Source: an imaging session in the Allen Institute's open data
# A motor cortex neuron that moves a water spout, and bursts as it nears

For 18 minutes, one neuron in a mouse's motor cortex controlled the approach of a water spout. The task was made harder four times, until a reward cost more than five times as much signal as at the start. The mouse still collected water on 92 of 104 trials. That looks like a neuron being trained to fire more, yet its average activity was the same as it had been at rest.

What set the task apart was when the neuron fired. It was about eight times more likely to start a burst once the spout was close, and it surged as the spout arrived. Cause may have run both ways: the cell drew the spout in, and the nearing spout probably drew out the cell. Meanwhile a neighbour that had ignored these bursts gradually joined them, and peaked ahead of them.

## The circuit and the task

The cells lay 150 µm deep in primary motor cortex, in upper layer 2/3, of a ten-month-old male mouse, head-fixed and water-restricted. Excitatory neurons in this layer receive sensory and thalamic input, excite one another, and drive the deeper cells that send commands out of the cortex. Here they carried the calcium indicator GCaMP8s, concentrated in the cell body. Activity is given as ΔF/F, the percentage rise in fluorescence above baseline. The experimenter picked 24 cells, which were followed through 103 seconds of rest and then through the task.

One of them, the conditioned neuron, set the speed of the spout. After a tone, the spout had ten seconds to travel 7 mm, and a lick after its arrival released water. At least three seconds later, once the neuron was quiet, the spout withdrew for the next trial. The rig's control signal followed this neuron's fluctuations, which confirms both the cell's identity and the timing. The signal did freeze for 28% of the time, typically for 0.7 seconds, about equally on successful and failed trials.

In published work on this task, mice improve within tens of trials. The conditioned neuron's response roughly doubles by trial 40, while most neighbours change little (Daie and colleagues, bioRxiv, 2026). The present mouse succeeded on its first 17 trials, so its problem was to keep up as the demand rose. Its earlier training is unknown. All measurements below come from this one session.

## The neuron kept up with little change in average activity

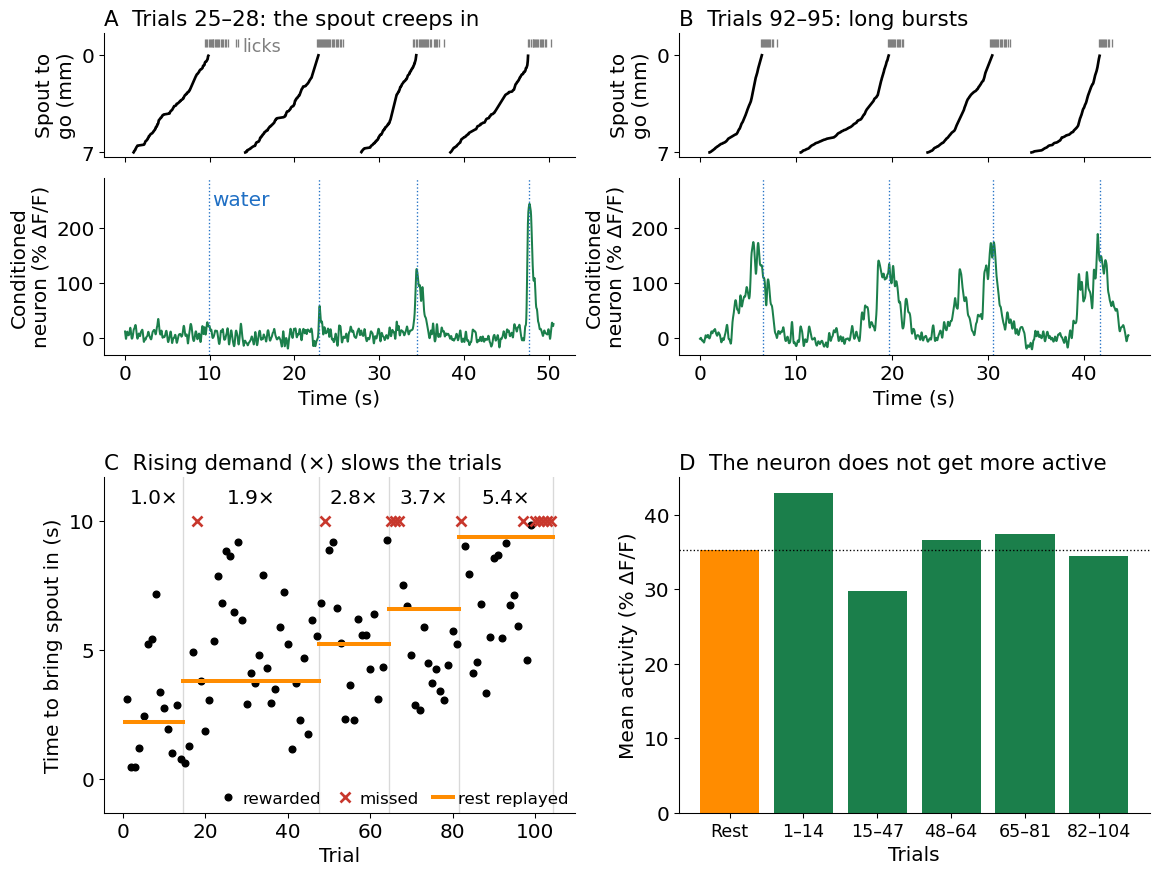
*A, B: spout travel and the conditioned neuron on early and late trials. C: duration of every trial, with the median expected from resting activity in orange. D: mean activity at rest and at each level of demand, including the pauses between trials.*

The signal needed for a reward rose in steps to 1.9, 2.8, 3.7 and finally 5.4 times its starting value. The median trial, failures included, lengthened from 2.6 to 8.6 seconds, and success fell from 14 of 14 trials to 16 of 23. The neuron averaged 35% ΔF/F at rest and 35% in the task, ranging from 30% to 43% across the five levels. Its resting activity, played through the same rules, would have earned about 90 rewards against the 92 obtained, though the two halves of that short rest give 81 and 103.

Much of the spout's travel needed no bursts. The threshold for movement lay below the cell's quiet fluorescence, so baseline light and noise made the spout creep forward. This creep supplied an estimated 46% of all travel. At the first two levels it could finish a trial alone, in about five and eight seconds, and nine early rewards came without a burst. At the last three levels it would have needed 11 to 15 seconds, so the neuron had to contribute. In 10 of the 12 failed trials it produced no burst.

The flat average hides a dip and a recovery. While the spout was travelling, the neuron averaged 39% in the first 14 trials, 20% in trials 15 to 47 and 37% in trials 82 to 99. Its activity then collapsed to 16% during five final failures. Its baseline also brightened by 14%, against 5% in the typical cell, which sped the creep and could reflect either drift or steady firing. In trials 82 to 99 the mouse won 16 of 18 rewards, where resting activity would have won about 10, or 14 with the brighter baseline. The neuron thus rallied as demand rose, but only to a level it had shown at the start.

## Bursts began as the spout came near

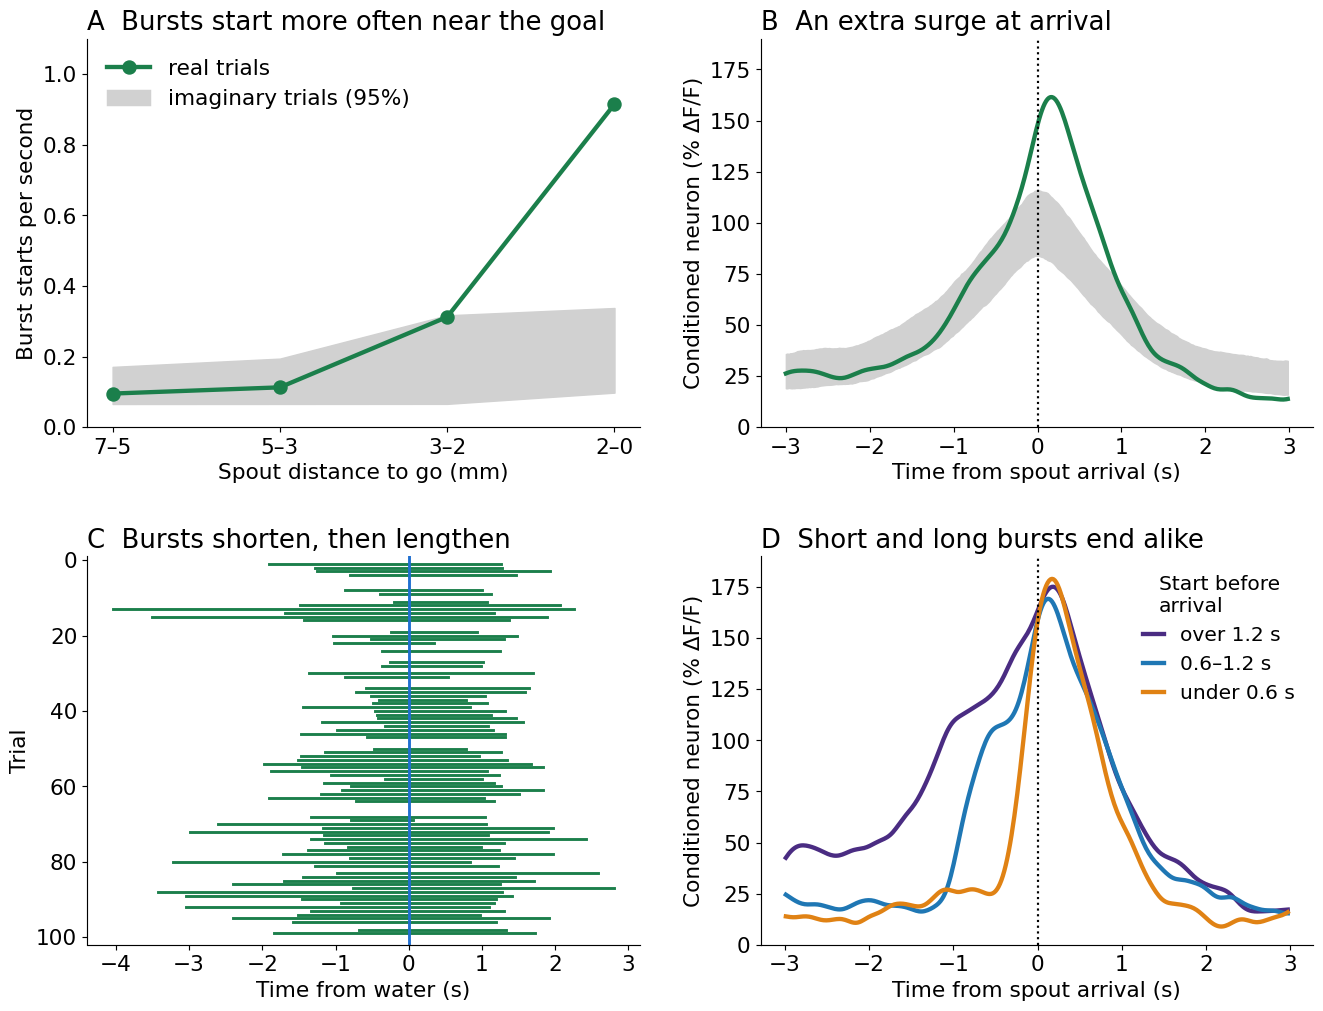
*A: how often bursts began at each spout distance. B: activity around arrival. Grey bands show the same activity driving imaginary trials begun at random times. C: start and end of the burst on each rewarded trial that had one. D: those bursts, averaged by how early they began.*

A burst here means a calcium event exceeding 100% ΔF/F. The neuron made 111 in the task, about six a minute, against six to nine a minute at rest, where several events lay close to that limit. Those in the task were longer, at a median of 2.1 seconds against 1.4. They seldom followed the tone: only 7 of 104 trials had a burst begin in the first second.

They followed the spout. From trial 15 onward, bursts began at 0.13 per second while the spout was more than 2 mm from its goal, and at nearly one per second once it was closer. Distance predicted a burst much better than elapsed time did. The last 2 mm were not the only trigger, since 54 of the 77 bursts that began during these trials started farther out.

Some such relation is built in, because a stirring cell brings the spout nearer. Imaginary trials, driven by the same activity but started at random moments, measure that effect. They gave a 1.6-fold rise near the goal (95% range 0.8 to 2.9). The real rise was 7.8-fold, larger than in any of 1,000 such replays. Activity also surged to about 160% just after real arrivals, against about 100% at imaginary ones. That peak came too late to move the spout.

The 23 bursts that began near the goal led the tongue's next touch by a median of 0.45 seconds, so they were not a response to water. They could still belong to the start of licking. The sensor registered only contact, 99% of it with the spout within 1 mm of its goal, so earlier reaches of the tongue would have gone unseen.

The probable mechanism is a loop through the animal. The mouse senses the approaching spout, perhaps with its whiskers, and prepares or makes a movement in which this neuron takes part. That speeds the spout, which strengthens the stimulus. The movement is a guess, and a directly sensory response could look similar. Either way, higher demand would hurt twice: each burst achieves less, and the creep may no longer bring the spout close enough to provoke one.

## Bursts began earlier but ended the same way

The bursts that delivered water grew from a median of 1.7 seconds at the second level of demand to 3.5 seconds at the last. They grew no taller, peaking at 199% and 177%. Most of the extra length lay before the reward: their start moved from 0.7 to 1.5 seconds ahead of water, while their end stayed 1.0 to 1.3 seconds after it. That tail includes the decay of the calcium signal, so firing probably dropped soon after water came. Harder trials automatically favour longer bursts, but second-level activity replayed at the final demand gave only 2.1 seconds.

The endings were orderly. The middle half of them fell within a span of 0.47 seconds relative to arrival, against 0.90 seconds in imaginary trials (p = 0.002). The surge at arrival is enough to explain this. Bursts that began early first reached a shoulder of about 110%, while late ones rose in one step. Both peaked near 175% within 0.2 seconds after arrival, then faded along much the same curve.

Evidence that the cell held on until the goal is weaker. Bursts lasted longer when more work remained at their start (rank correlation 0.45, against 0.14 by chance; p = 0.015). But of those begun more than 2 mm out, 83% lasted until arrival, only a little above the 73% in imaginary trials (p = 0.05).

The neuron may therefore receive two drives: a variable one during the approach, and a stereotyped one as the mouse meets the spout. A slower spout would pull the two apart and lengthen the burst without any change in synapses. Long bursts were also available from the start, with a median of 2.5 seconds in the first 14 trials. Their later growth need not be learning.

## The neuron kept some partners and lost others

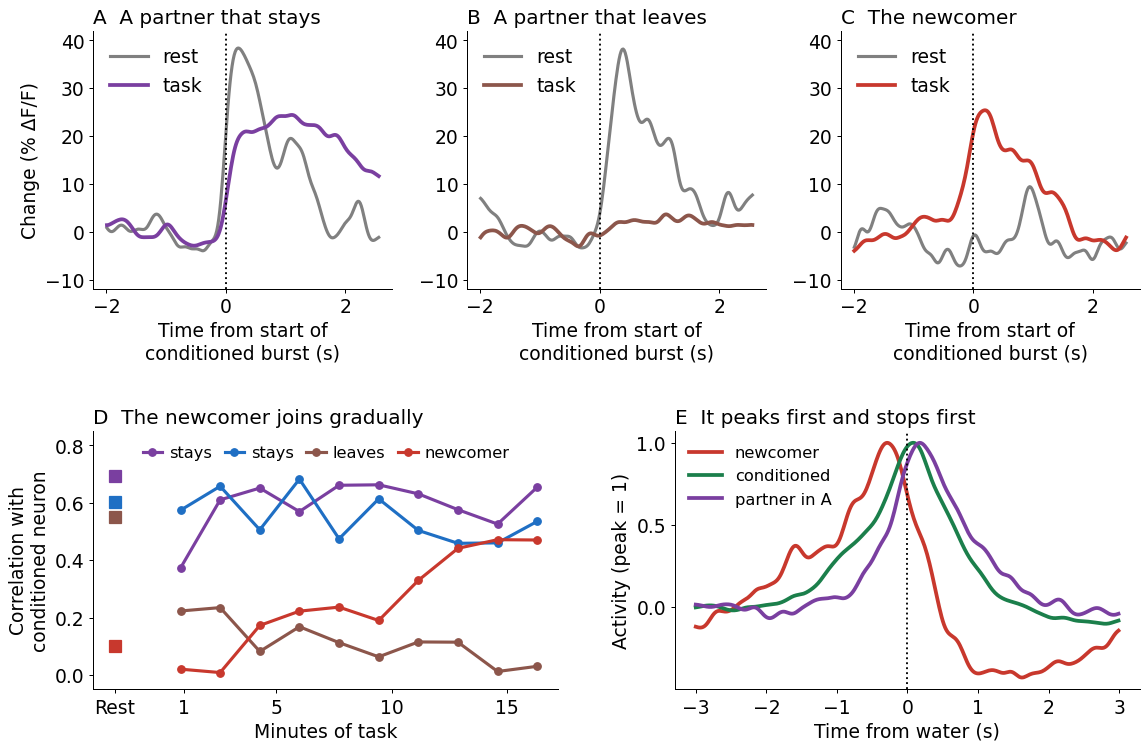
*A–C: three neighbours around the start of the conditioned neuron's bursts. D: correlation with the conditioned neuron at rest and through the task. E: the order of activity around water.*

The conditioned neuron belonged to a small group before the task began. At rest, three cells tracked it closely, with correlations of 0.69, 0.60 and 0.55. The first two remained partners in the task, at 0.59 and 0.54, while the typical cell had a correlation of just 0.02. Across the 23 neighbours, coupling at rest predicted coupling in the task (r = 0.72, or 0.39 without those two). The partners shared no frame-to-frame noise with the conditioned neuron, so they are unlikely to be second views of the same cell.

Membership was not fixed, however. The third partner fell from 0.55 to 0.13, although it stayed as bright and still made large transients of its own. The next two fell from 0.42 to about zero and from 0.37 to 0.12. A weaker partner rose from 0.24 to 0.45, a change that so short a rest could produce by chance. Even the closest partner changed its part: it showed no average response just after water in the first 14 trials, and a 45% response from trial 48 onward.

Other work finds that rapid learning largely preserves the correlations within motor cortex (Sadtler and colleagues, 2014; Golub and colleagues, 2018). The stable core here fits that picture and probably reflects shared input or mutual excitation. The cells that left show that a large burst in the conditioned neuron does not always mark the same network event. Bursts at rest and bursts for water may accompany different movements that both use this neuron.

## A newcomer joined, and peaked first

One cell changed over the course of the session. Its correlation with the conditioned neuron was 0.10 at rest and 0.02 in the first minutes of the task, and it reached 0.47 by the end. This was by far the largest rise among the 23 neighbours. Part of it came as the image began to shift, as described below. But allowing for brain motion and for the background glow shared by quiet cells left it largely intact, at 0.11 rising to 0.45.

The newcomer achieved this mainly by falling quiet at other times. Between the first and last levels of demand, its signal away from rewards fell from 28% to 13%. Its signal in the second before water rose from 33% to 59%, but against a baseline that dimmed by 14%; its actual brightness at that moment barely changed. On average it peaked 0.3 seconds before water, whereas the conditioned neuron and its three task partners peaked 0.1 to 0.2 seconds after. It was already shutting down as they reached their maximum.

Daie and colleagues found that learning reroutes preparatory activity toward the cells controlling the spout, but that activity precedes the tone, seconds before the newcomer's peak. Nor does the newcomer's lead show that it drives anything. With each cell's average time course around reward taken away, the correlation rose only from 0.05 to 0.19 between the first and last thirds of the session. Most of the new coupling is therefore shared timing, as would arise if both cells took part in an increasingly stereotyped action. The newcomer was also singled out after the fact.

## A few cells followed the task, and about half did not

Over the first 71 trials, when the image was steadiest, 11 of the 24 cells changed reliably at some point in the trial. Six rose clearly around the reward: the conditioned neuron, its three task partners, the newcomer and one other. Two more rose by about 10% when the spout withdrew. Three changed by only 5% to 6%, which background light or motion could explain. None rose further at the tone, though it came soon after the withdrawal and a weak response could have been masked.

The other 13 cells showed no reliable response. At least five were plainly active, with 16 to 24 large transients each, at times that the trial did not predict.

One good cell was enough to tell the moment of reward from the early part of a trial. On held-out trials the conditioned neuron was 90% correct, partly by design, where guessing gives 50%. Its closest partner, which had no control over the spout, reached 88%, and all 23 neighbours together reached 91%. Randomly chosen neighbours gave 72% with four cells, 81% with eight and 89% with sixteen. The signal was thus concentrated in a few cells that largely repeated one another, as expected if they share a drive. Continued drinking, one to two seconds after water, was harder to read, at 73% from all the neighbours.

The sixth reward cell behaved differently. On the nine rewards that arrived without a burst, it rose by 43%, against 9% on other early rewards. The mouse licked normally on those trials, while the conditioned neuron's partners responded weakly or not at all. This is a small, unplanned comparison. It hints that the mouse had two ways of meeting the spout, each engaging different cells, and that licking alone is not enough to drive the main group.

## Most apparent suppression was movement of the image

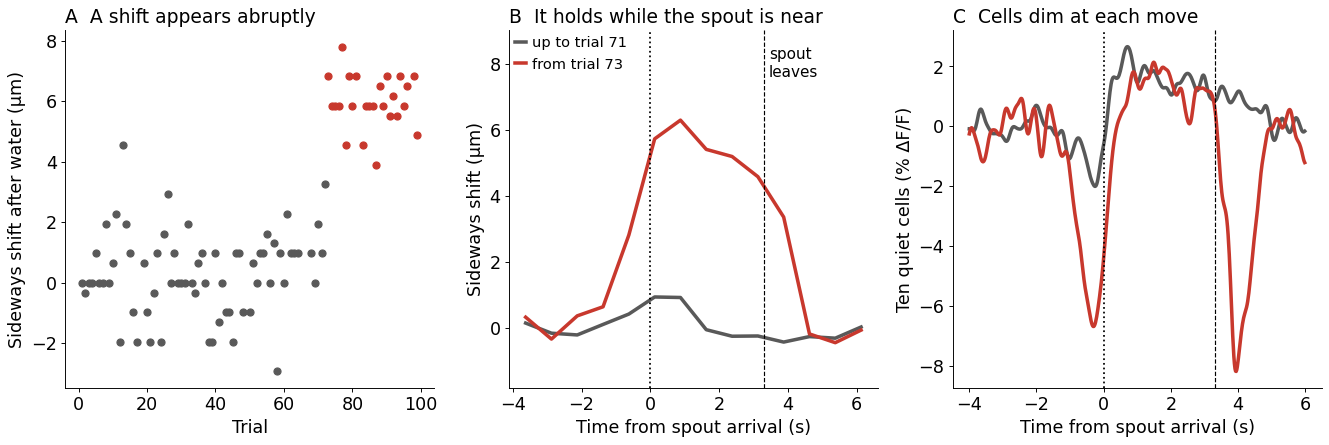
*A: sideways displacement of the image on each rewarded trial. B: its time course. C: the accompanying signal in ten weakly active cells. Dashed lines mark the typical time of spout withdrawal on late trials.*

The newcomer was the one convincingly suppressed cell. Between 1 and 2.5 seconds after water, its signal lay 12 percentage points below its mid-trial level, close to where it sat at rest. Local inhibition during drinking could do this, as could the loss of the input that drives it during the approach.

Late in the session many more cells seemed to be suppressed. Six dimmed just before the spout arrived, and at least nine dimmed by 6% to 17% as it withdrew. These dips coincided with a mechanical change. From trial 73, the image slid sideways by about 6 µm on every rewarded trial, stayed there while the spout was near, and slid back when it left. Before then the median shift had been zero. Quiet cells dimmed at each move and recovered in between, as expected if the rig's tracking briefly lagged behind them.

The shift grew as the spout advanced, and occurred on some failed trials without water. The spout assembly may have begun to press on something, or the mouse may have adopted a new posture. This cannot explain the conditioned neuron's bursts, which already favoured the near spout sevenfold before the shift appeared. It does make late amplitudes less certain, and the neuron's peaks were lower after it began.

## What this adds

In this mouse, high performance under rising demand came from a lively neuron, a rule that gave away nearly half the distance, and bursts that came as the spout neared and lengthened as the task grew harder. Neighbours whose activity earned nothing changed too. Whether any synapse changed is unknown, and without tongue, limb or whisker measurements the bursts cannot be assigned to sensation, movement or intention. The proposed loop does make a plain prediction: a spout brought close by the experimenter, with the neuron disconnected from it, should still call forth the burst.

